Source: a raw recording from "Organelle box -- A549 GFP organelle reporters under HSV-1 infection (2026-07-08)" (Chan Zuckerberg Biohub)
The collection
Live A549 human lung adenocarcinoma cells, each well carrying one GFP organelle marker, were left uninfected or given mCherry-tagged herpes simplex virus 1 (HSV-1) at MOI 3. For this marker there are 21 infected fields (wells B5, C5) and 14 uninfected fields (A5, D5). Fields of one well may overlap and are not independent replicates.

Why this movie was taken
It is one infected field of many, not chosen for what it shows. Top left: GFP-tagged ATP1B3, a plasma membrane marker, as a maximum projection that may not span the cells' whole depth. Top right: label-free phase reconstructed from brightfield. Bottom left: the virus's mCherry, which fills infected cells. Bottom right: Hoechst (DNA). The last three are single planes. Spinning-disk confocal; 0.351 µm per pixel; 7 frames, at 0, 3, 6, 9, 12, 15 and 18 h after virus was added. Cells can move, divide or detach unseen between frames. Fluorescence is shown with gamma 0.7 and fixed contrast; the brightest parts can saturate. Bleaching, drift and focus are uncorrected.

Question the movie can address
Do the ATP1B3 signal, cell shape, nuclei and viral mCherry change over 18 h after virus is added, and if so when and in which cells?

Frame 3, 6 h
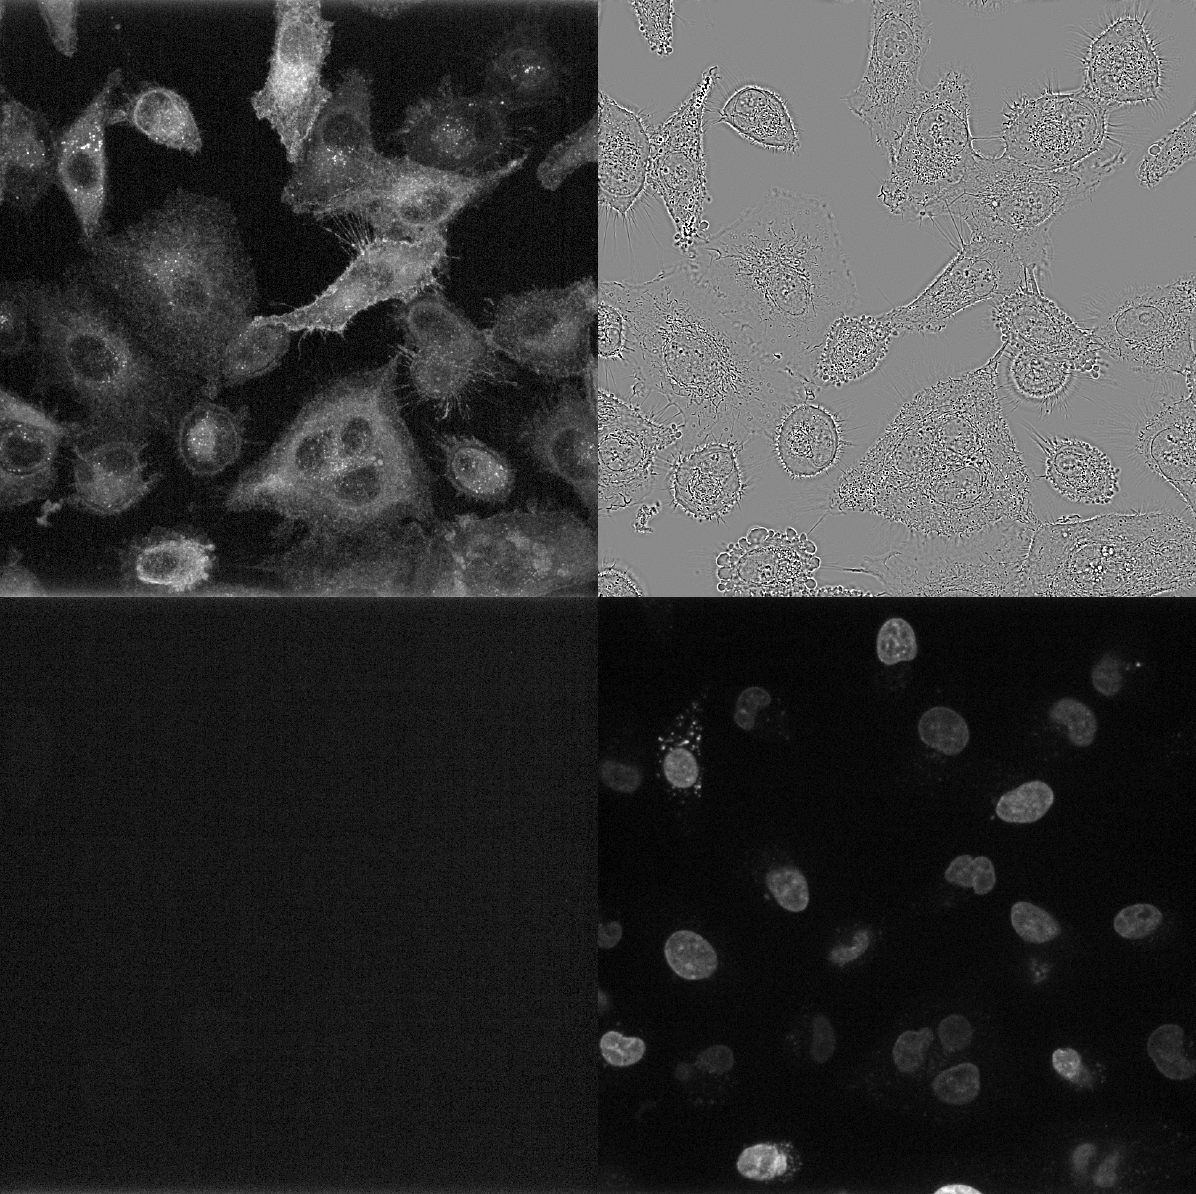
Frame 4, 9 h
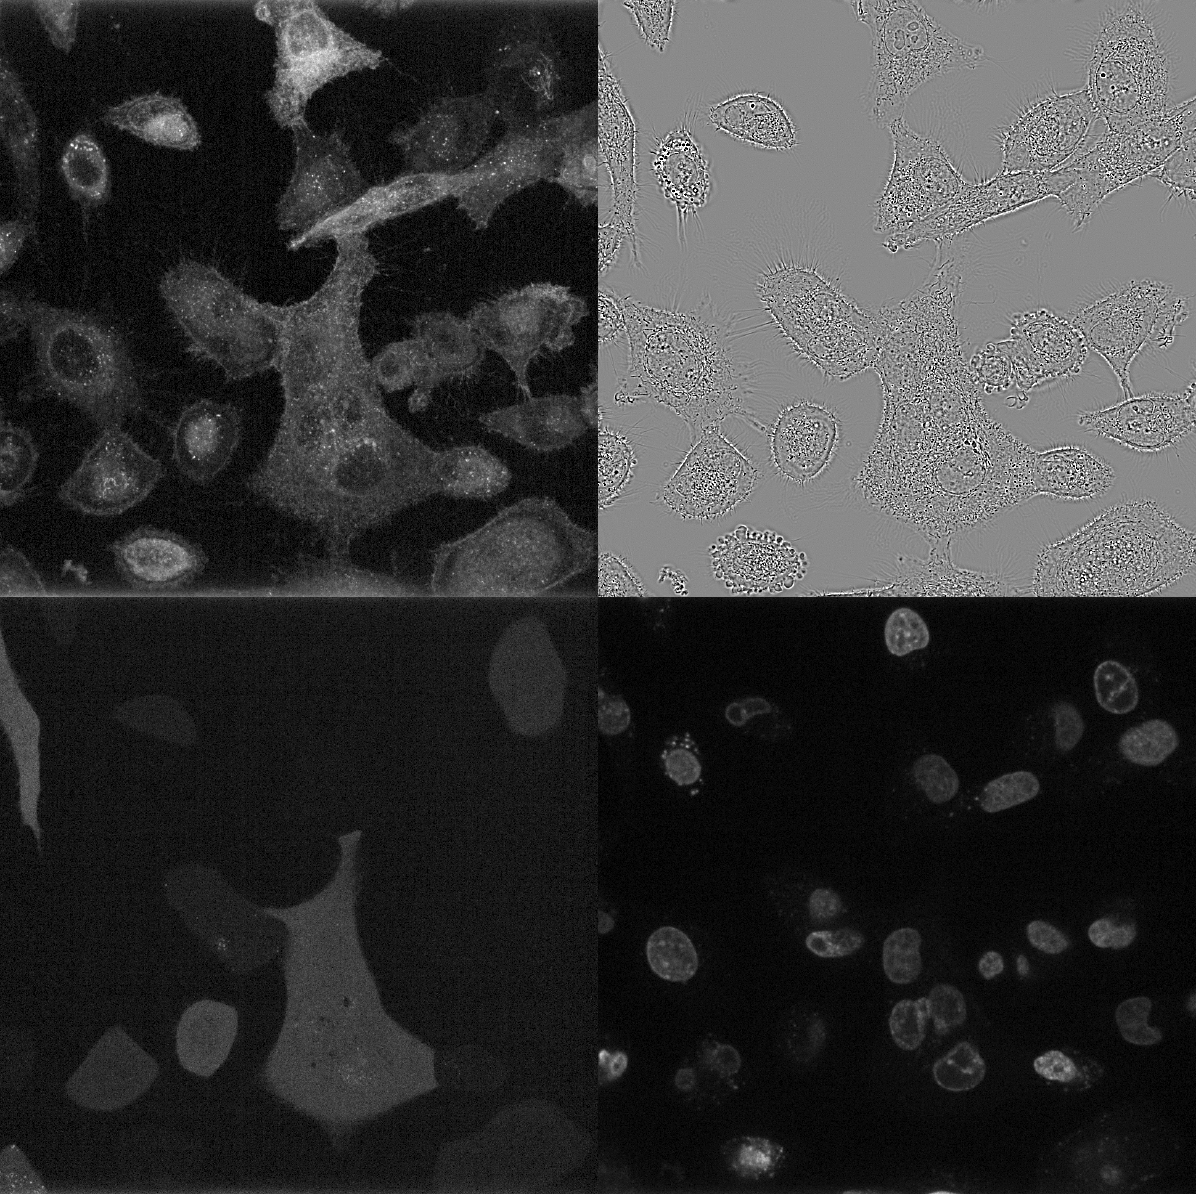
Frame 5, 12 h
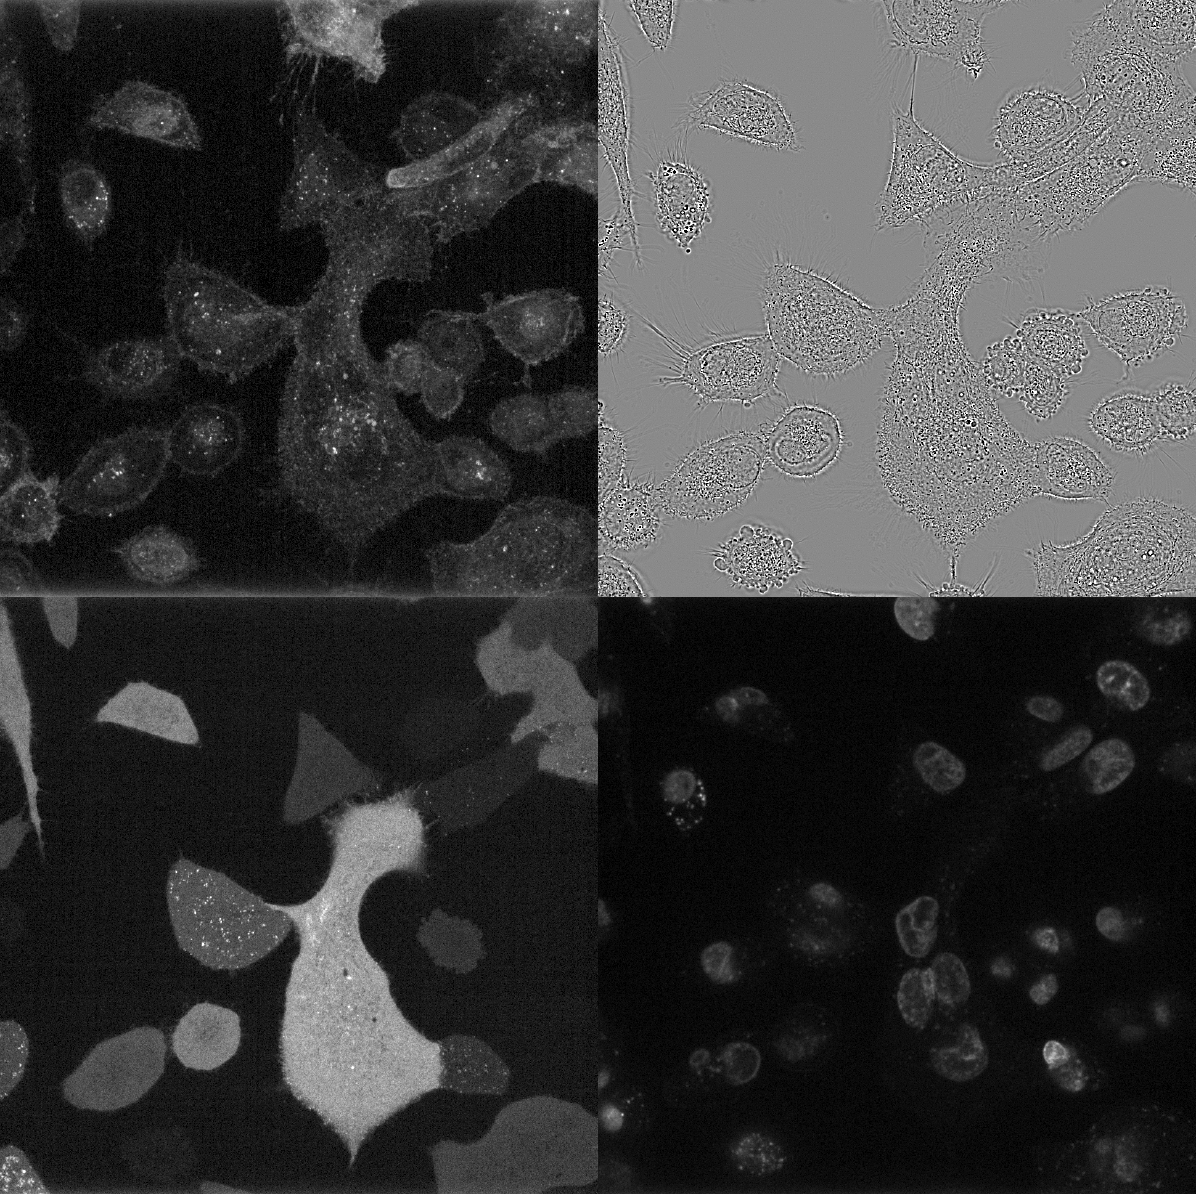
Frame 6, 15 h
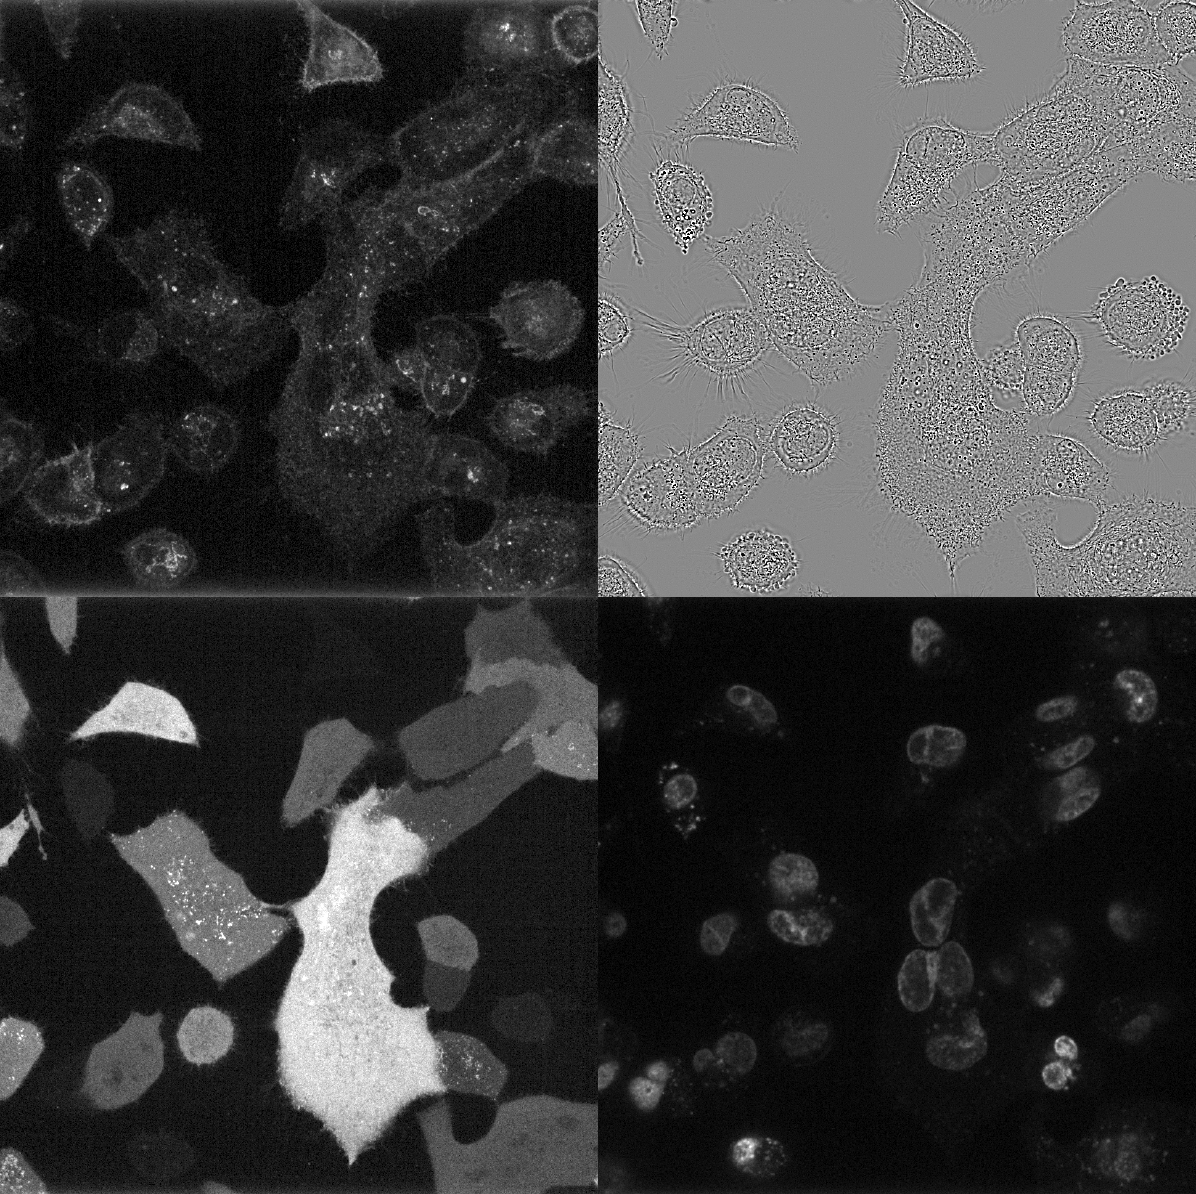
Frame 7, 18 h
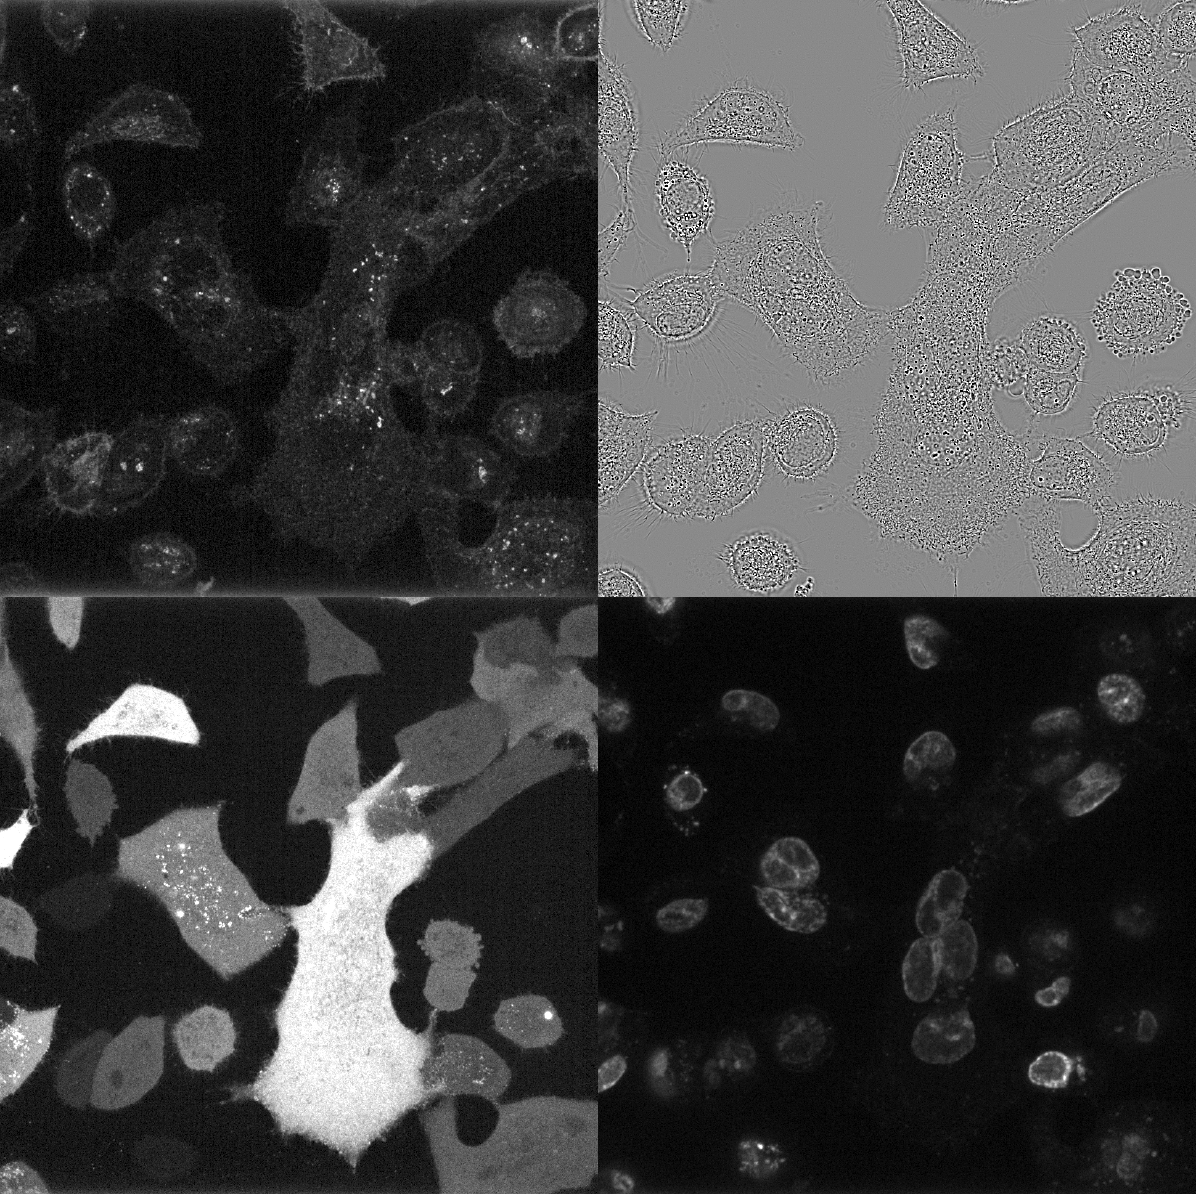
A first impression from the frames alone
A cell that contracted early spreads again while its viral mCherry rises. The cell is flat at 6 h, a compact oval with retraction fibres and faint mCherry at 9 h, and broad and angular again at 15-18 h with much brighter mCherry. Rounding in HSV-1 infection is usually treated as a progressive cytopathic effect. Here adhesion and spreading seem to recover during viral expression. Virus-driven remodelling, recovery from a transient contraction, or membrane gained from a merged neighbour could each explain it. The 3 h interval leaves the cell's identity fairly secure but not certain.

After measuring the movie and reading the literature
Some herpes-infected cells shrink, then spread out again
A few herpes-infected lung cells (4 of 14 that could be outlined cleanly) pull in and then flatten out again hours later while the virus's red protein rises; the cell first flagged ends up with two nuclei, so it probably merged with a neighbour, and the cause of the re-flattening is untested.

Limits first: nothing here tests why cells respread. Inactivated virus, ROCK inhibition and dense imaging are not in the data, and the link to viral mCherry is weak (p=0.049 under the stricter rule, n=3 against 10, post hoc).

The flagged shape change is real. A cell left of the central gap is flat at 3 and 6 h (about 1,950 µm²), a compact oval with retraction fibres at 9 h (about 1,000-1,100 µm²), still compact at 12 h, and broad at 15 and 18 h (about 1,750 and 1,850 µm²), while linearised mCherry climbs from about 5 to 94. GFP, phase and single-plane mCherry agree. Neighbouring nuclei stay sharp, so projection or focus does not explain it.

The first reader missed that the flat cell has one nucleus to 6 h and the oval has two at 9 h. The best reading is fusion with the compact neighbour beside it at 6 h; a divided nucleus is less likely but not excluded. Since both nuclei were inside by 9 h and regrowth came after 12 h, fusion alone does not time the respreading, and final area does not exceed the two starting cells together.

Of 14 clean outlines in four infected fields, 4 regrew at least 1.5-fold after 12 h: the target, two cells in B5_7 and one in C5_1. The last three show one nucleus and looked spread earlier. In B5_7 two touching cells contracted together by 6 h; the one with earlier, brighter mCherry respread by 15 h, its partner stayed round. Ten outlines did not regrow, and B5_6 gave none, so this is a minority behaviour.

Two uninfected fields showed mitotic rounding only by eye. As a tracked proxy, nuclear area dipped in 37 of 54 infected and 4 of 35 uninfected nuclei; dip plus recovery occurred in 17 of 54 and 2 of 35. Contraction is therefore infection-linked. Recovery once contracted was no commoner with virus (17 of 37 against 2 of 4), so virus-driven recovery is not shown; flatter or healthier cells may simply recover and express more.

No paper accompanies the record. The nearest known result is vaccinia, where infected cells contract then respread (PMC5425256). For HSV-1, a late tegument complex at focal adhesions slows rounding (PMC5215335), a plausible but untested route. Another study found volume oscillations with vaccinia but not HSV (PMC6249643). What is left as new is the contraction and respreading cycle in a few HSV-1-infected A549 cells: a new case of a known kind, mechanism open.

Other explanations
1. Area gained by fusion. For the target: one nucleus becomes two and mCherry is uniform across the oval. Against as sole cause: both nuclei are inside by 9 h, area rises only after 12 h, and one-nucleus cells respread elsewhere. Fusion in the target 0.8; sole cause of regrowth 0.1.
2. Mitosis with failed cytokinesis. For: rounding then flattening with two nuclei, 3 h gaps; mitotic rounding does occur in controls. Against: compact at both 9 and 12 h; Hoechst sum of each nucleus at 15 h (58, 54) is about the flat cell's 6 h value (56) and above the syncytium's per-nucleus value (about 38), where halving would be expected unless the cell was 4N. The 9 h values (18, 38) would by themselves fit halving, but those nuclei were partly out of plane. One unassigned nucleus enters the syncytium, so this stays possible, 0.1.
3. Two overlapping cells rather than one fused cell. Against: uniform mCherry, no clear lasting boundary, though a faint GFP ridge crosses the oval at 12 h; 0.15.
4. Wrong identity between frames. 0.05 for the flat-cell link; 0.3 for which neighbour gave the second nucleus.
5. Dim edges lost early so mCherry area grows artificially. Areas at 12-18 h change little with threshold; phase agrees; 0.05.
6. General recovery from contraction, or flatter, healthier cells expressing more reporter. For: dipped nuclei recover at similar rates with or without virus, though only 4 uninfected nuclei dipped. Against: in the B5_7 pair only the brighter cell respread. 0.5.

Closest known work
Nearest: PMC5425256 (opened at passages): vaccinia contracts HeLa cells, maximum about 3 h 40 min, after which they respread as F11 is lost, with cell area quantified. Same: infection-linked contraction then respreading. Differs: poxvirus, blebbing, hours earlier, known viral gene. Left as new: the same cycle in a few HSV-1-infected A549 cells at 9-18 h.
PMC6249643 (opened at passages): vaccinia, but not HSV, gives volume oscillations in HeLa; HSV-1 CPE from 8-10 h, sampled at 0 and 8-16 h. Measures volume, not footprint; HSV respreading not described in the passages read. It speaks mildly against a general HSV cycle.
PMC5215335 (opened at passages): HSV-1 pUL7-pUL51 localises to focal adhesions and slows rounding and detachment. Differs: rounding delayed, not reversed, in the passages read.
PMC13556964 (opened at passages): review of HSV-1 syncytia; fusion is known.
PMC6570482 (opened at passages): single-cell live HSV-1 variability in onset and rate; no shape cycle in the passages read.

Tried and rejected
First watershed split and merged cells, so its areas were not used alone. Automatic target areas that leaked into the syncytium (4,800 µm² or more at 9 h, 10,800-13,100 at the lowest threshold at 15-18 h) were dropped; 9 h was remeasured in a crop. GFP areas were too threshold-sensitive. Tracks discarded as merging or unclear: main (451,344), C5_1 (391,330), (422,171), (124,187), B5_6 (150,361); others had only one time point. Field-wide respreading rejected: infected GFP cover falls to about 0.6 and stays there, with only the main field rising slightly, 0.57 to 0.63. A firm mCherry link was rejected after the stricter test. Recovery as infection-specific was not supported (17/37 against 2/4). Ten literature searches found no HSV respreading report.

